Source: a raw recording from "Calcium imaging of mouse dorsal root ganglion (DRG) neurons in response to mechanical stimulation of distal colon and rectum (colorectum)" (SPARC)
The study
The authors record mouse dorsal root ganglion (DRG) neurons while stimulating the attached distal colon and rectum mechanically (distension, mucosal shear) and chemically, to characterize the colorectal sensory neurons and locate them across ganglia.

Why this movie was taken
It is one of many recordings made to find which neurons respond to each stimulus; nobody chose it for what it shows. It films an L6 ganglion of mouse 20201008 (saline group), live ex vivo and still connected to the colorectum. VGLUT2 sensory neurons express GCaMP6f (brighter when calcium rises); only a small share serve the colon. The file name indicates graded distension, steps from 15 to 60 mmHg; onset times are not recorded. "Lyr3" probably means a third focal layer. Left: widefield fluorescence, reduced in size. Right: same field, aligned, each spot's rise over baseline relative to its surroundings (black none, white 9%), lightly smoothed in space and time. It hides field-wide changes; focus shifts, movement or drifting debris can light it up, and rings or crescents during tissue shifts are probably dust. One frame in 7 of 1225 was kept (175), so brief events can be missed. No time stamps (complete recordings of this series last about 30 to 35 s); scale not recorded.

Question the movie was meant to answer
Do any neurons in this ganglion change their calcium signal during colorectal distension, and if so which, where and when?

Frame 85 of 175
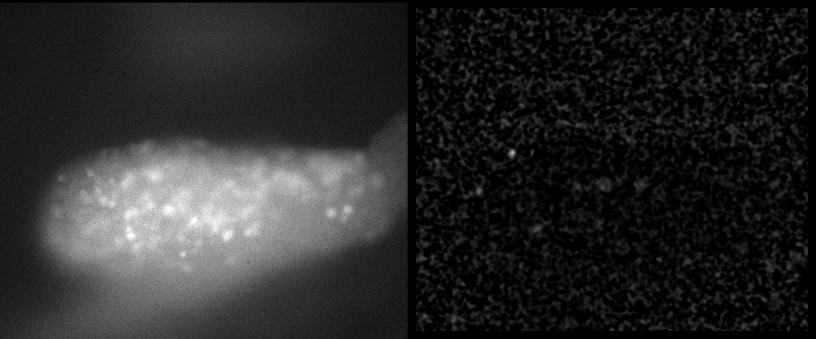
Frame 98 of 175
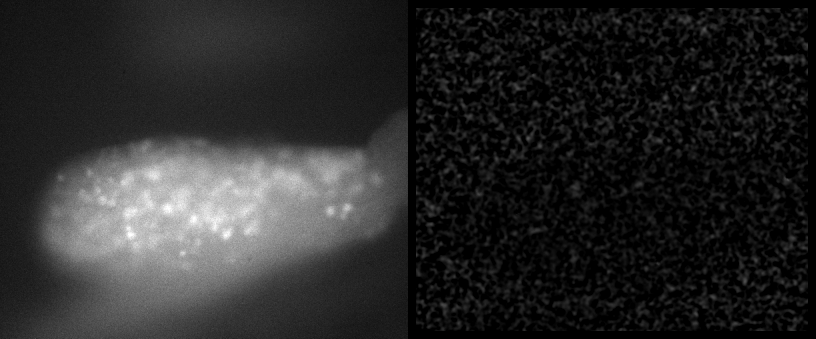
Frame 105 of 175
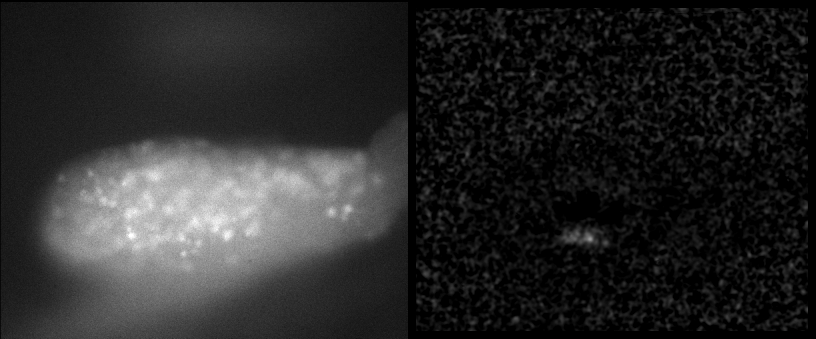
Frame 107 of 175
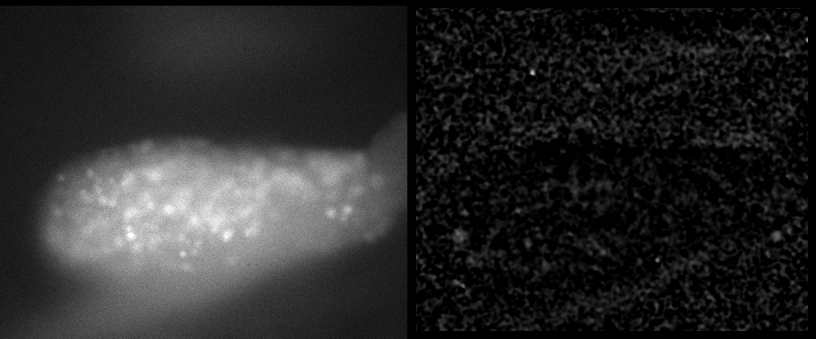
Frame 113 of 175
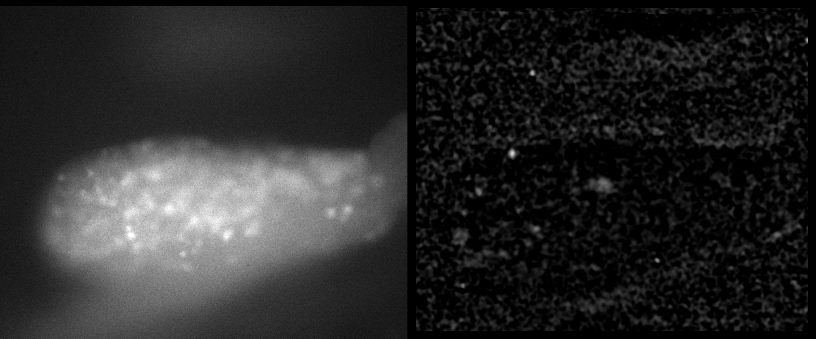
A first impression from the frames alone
A nearly invisible neuron gives the largest calcium rises, recruited in the two strongest holds and then bursting without movement. Frames: a compact spot at one fixed place is clear at 85, 90 and 95 (third hold), absent at 98 to 110, present from 113 and at the map ceiling through the fourth hold and after release (130 to 143). It is weak at 150, back at 155, gone by 163 to 170 and bright again at 175. Most of the post-release activity happens while the tissue is still. Inference: this fits a high-threshold afferent with after-discharge, or a cell switched from quiet to spontaneous bursting after strong stretch. In both holds the rise starts more than about 1 s after the pull, so it does not track the onset of stretch. A spontaneous burster that happened to start late is the main rival, and the 175 burst, with no new pull, strengthens that rival.

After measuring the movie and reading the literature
One dim ganglion neuron outlasts stretch, but inconsistently
One barely visible sensory neuron lit up during the last two of four presumed bowel stretches and kept flashing after release, but a spot at the matching place in another recording of the same ganglion stayed almost silent during the last stretch and afterwards, so it is not shown to signal strong stretch.

What would settle the claim is missing: there is no unstimulated recording of this ganglion and no pressure log. The tests that could be run for stretch-locking were not significant, and the pattern did not repeat. The observation itself is sound.

In 1 of 3 recordings of this L6 ganglion, one faint soma brightens by up to 26% of local fluorescence, while none of 300 sampled loci exceeds 6.3%. It survives local registration, does not follow tissue movement, and is visible in the unsmoothed left panel, so neither map smoothing nor frame-skipping produced it. Tissue jerks imply four holds matching the published 5-s steps. The cell shows no event in holds 1 and 2, fires from 1.8 s into hold 3, stops in the gap, returns 1.4 s into hold 4, and continues after release to frame 160. It fires again from 171. More than half of its late activity follows release.

The interpretation fares worse. Registration predicts its position in the Lyr2 recording to within 1 px of an identically shaped spot; only 0.26% of tissue loci there have so large a peak nearby. That spot fires late in hold 2, about 0.3 s after pull 3 and late in hold 3, but not in hold 4 or after release. Its surroundings are equally sharp in hold 4, and even 30% of the main response would have been detected. Lyr1 shows nothing distinguishable. A fixed high threshold with after-discharge therefore repeats in 0 of 2 sister recordings, and I give it about 7%.

Across the two informative recordings, 6 of 7 event starts fall in presumed holds, which chance gives with p 0.12 because holds fill 57% of frames. Circular-shift tests give p 0.75 and 0.051. A different Lyr2 soma starts a large rise after all holds. I slightly favour irregular firing influenced by stretch (45%) over a spontaneous burster (43%); the data cannot separate them. Gut contractions remain untested. Cell identity across layers, colonic origin and pressure order are inferred.

The nearest paper opened, PMC6513768, classifies 791 colorectal neurons by distension thresholds in this preparation; I found no after-discharge or run-to-run change there or in the source text, though example-trace figures were unavailable. Ongoing discharge in stretched colonic endings is published. What remains new is a single cell whose response outlasts release once and is not reproduced: a caution against assigning a threshold from one run, for this cell only.

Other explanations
1. Spontaneous or slowly fluctuating burster that began late: about 43%, nearly level with the favoured reading. For: no significant hold-locking; burst at 171-175 with no pull; Lyr2 silent in hold 4; another Lyr2 soma (y239 x198) rises from about frame 155 with no hold. Against: quiet until 1.8 s into hold 3, and no event above 3 SD in any gap between holds in either run.

2. High-threshold afferent with after-discharge (first reader): about 7%. For: stepwise growth and persistence in 1 recording. Against: Lyr2 has an event in hold 2, one starting about 0.3 s after pull 3, and hold 4 at 0.2% (0.9% with global registration) against 11.3% here. Lost focus does not easily explain this: local sharpness in Lyr2 is 6.06% in hold 4 versus 6.16% in hold 3, the hold-3 peak is 0.85 of the main one, and the main response injected at only 0.3 gain would give 34 frames above 3 SD. Fatigue between runs, or the Lyr2 spot being another cell, could still rescue it.

3. Firing driven by colon contractions: about 4%. Not testable without gut pressure or gut video; ganglion motion does not track it (r 0.04).

4. Movement, focus, dust or processing: about 1%. Signal survives local registration, is in the left panel and travels with tissue between recordings.

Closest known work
Nearest, PMC6513768 (opened in part): same lab, ex vivo L6 GCaMP6f and 15-60 mmHg steps, 791 colorectal neurons including 18.2% high-threshold in L6. Same: cells that answer only higher pressures. Left as new: one cell with activity outlasting release and not reproduced in a sister recording; my keyword search there found no after-discharge or spontaneous firing.
PMC7991386 (opened): same method and classes; no post-release bursting in the text read.
PMC3791392 (opened by keyword): ongoing calcium discharge in mouse colonic spinal afferent endings during maintained stretch; endings, not somata, and no release.
PMC6288476 (opened by keyword): review of high-threshold colonic afferents; no match for after-discharge.
PMC4983075 (opened by keyword): history-dependent bladder afferent firing in cats.
PMC4220011 (opened by keyword): NaV1.9 supports responses to persistent colonic distension; no single-cell post-release bursting in the passages returned.
PMC13254814 (opened by keyword): bladder afferent classes; no after-discharge match.
PMC2838514: could not be opened.

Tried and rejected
Movement, focus, dust: rejected by local registration, motion correlations, control loci and cross-recording position.
Lyr2 silence in hold 4 as focus loss: unlikely by sharpness and injection.
Chance match of the Lyr2 spot: 0.26% of tissue loci.
Lyr2 and Lyr3 as simultaneous two-camera views: motion peaks (55 vs 81) and active cells differ; treated as separate runs, not proven.
Shared fine timing between runs: hold 2 r 0.64, p 0.04, but hold 3 r -0.53, p 0.92; rejected as inconsistent.
Measurement positive control: another main-movie spot (y191 x70) rises in all 4 holds and falls in gaps, so hold-locking is detectable, though stretch displacement could contribute.
Other-mouse movies: stimulus timing unclear, no firing-rate test made; I drop my earlier statement that 2 of 3 show late activity, because those cells were not separated from motion.

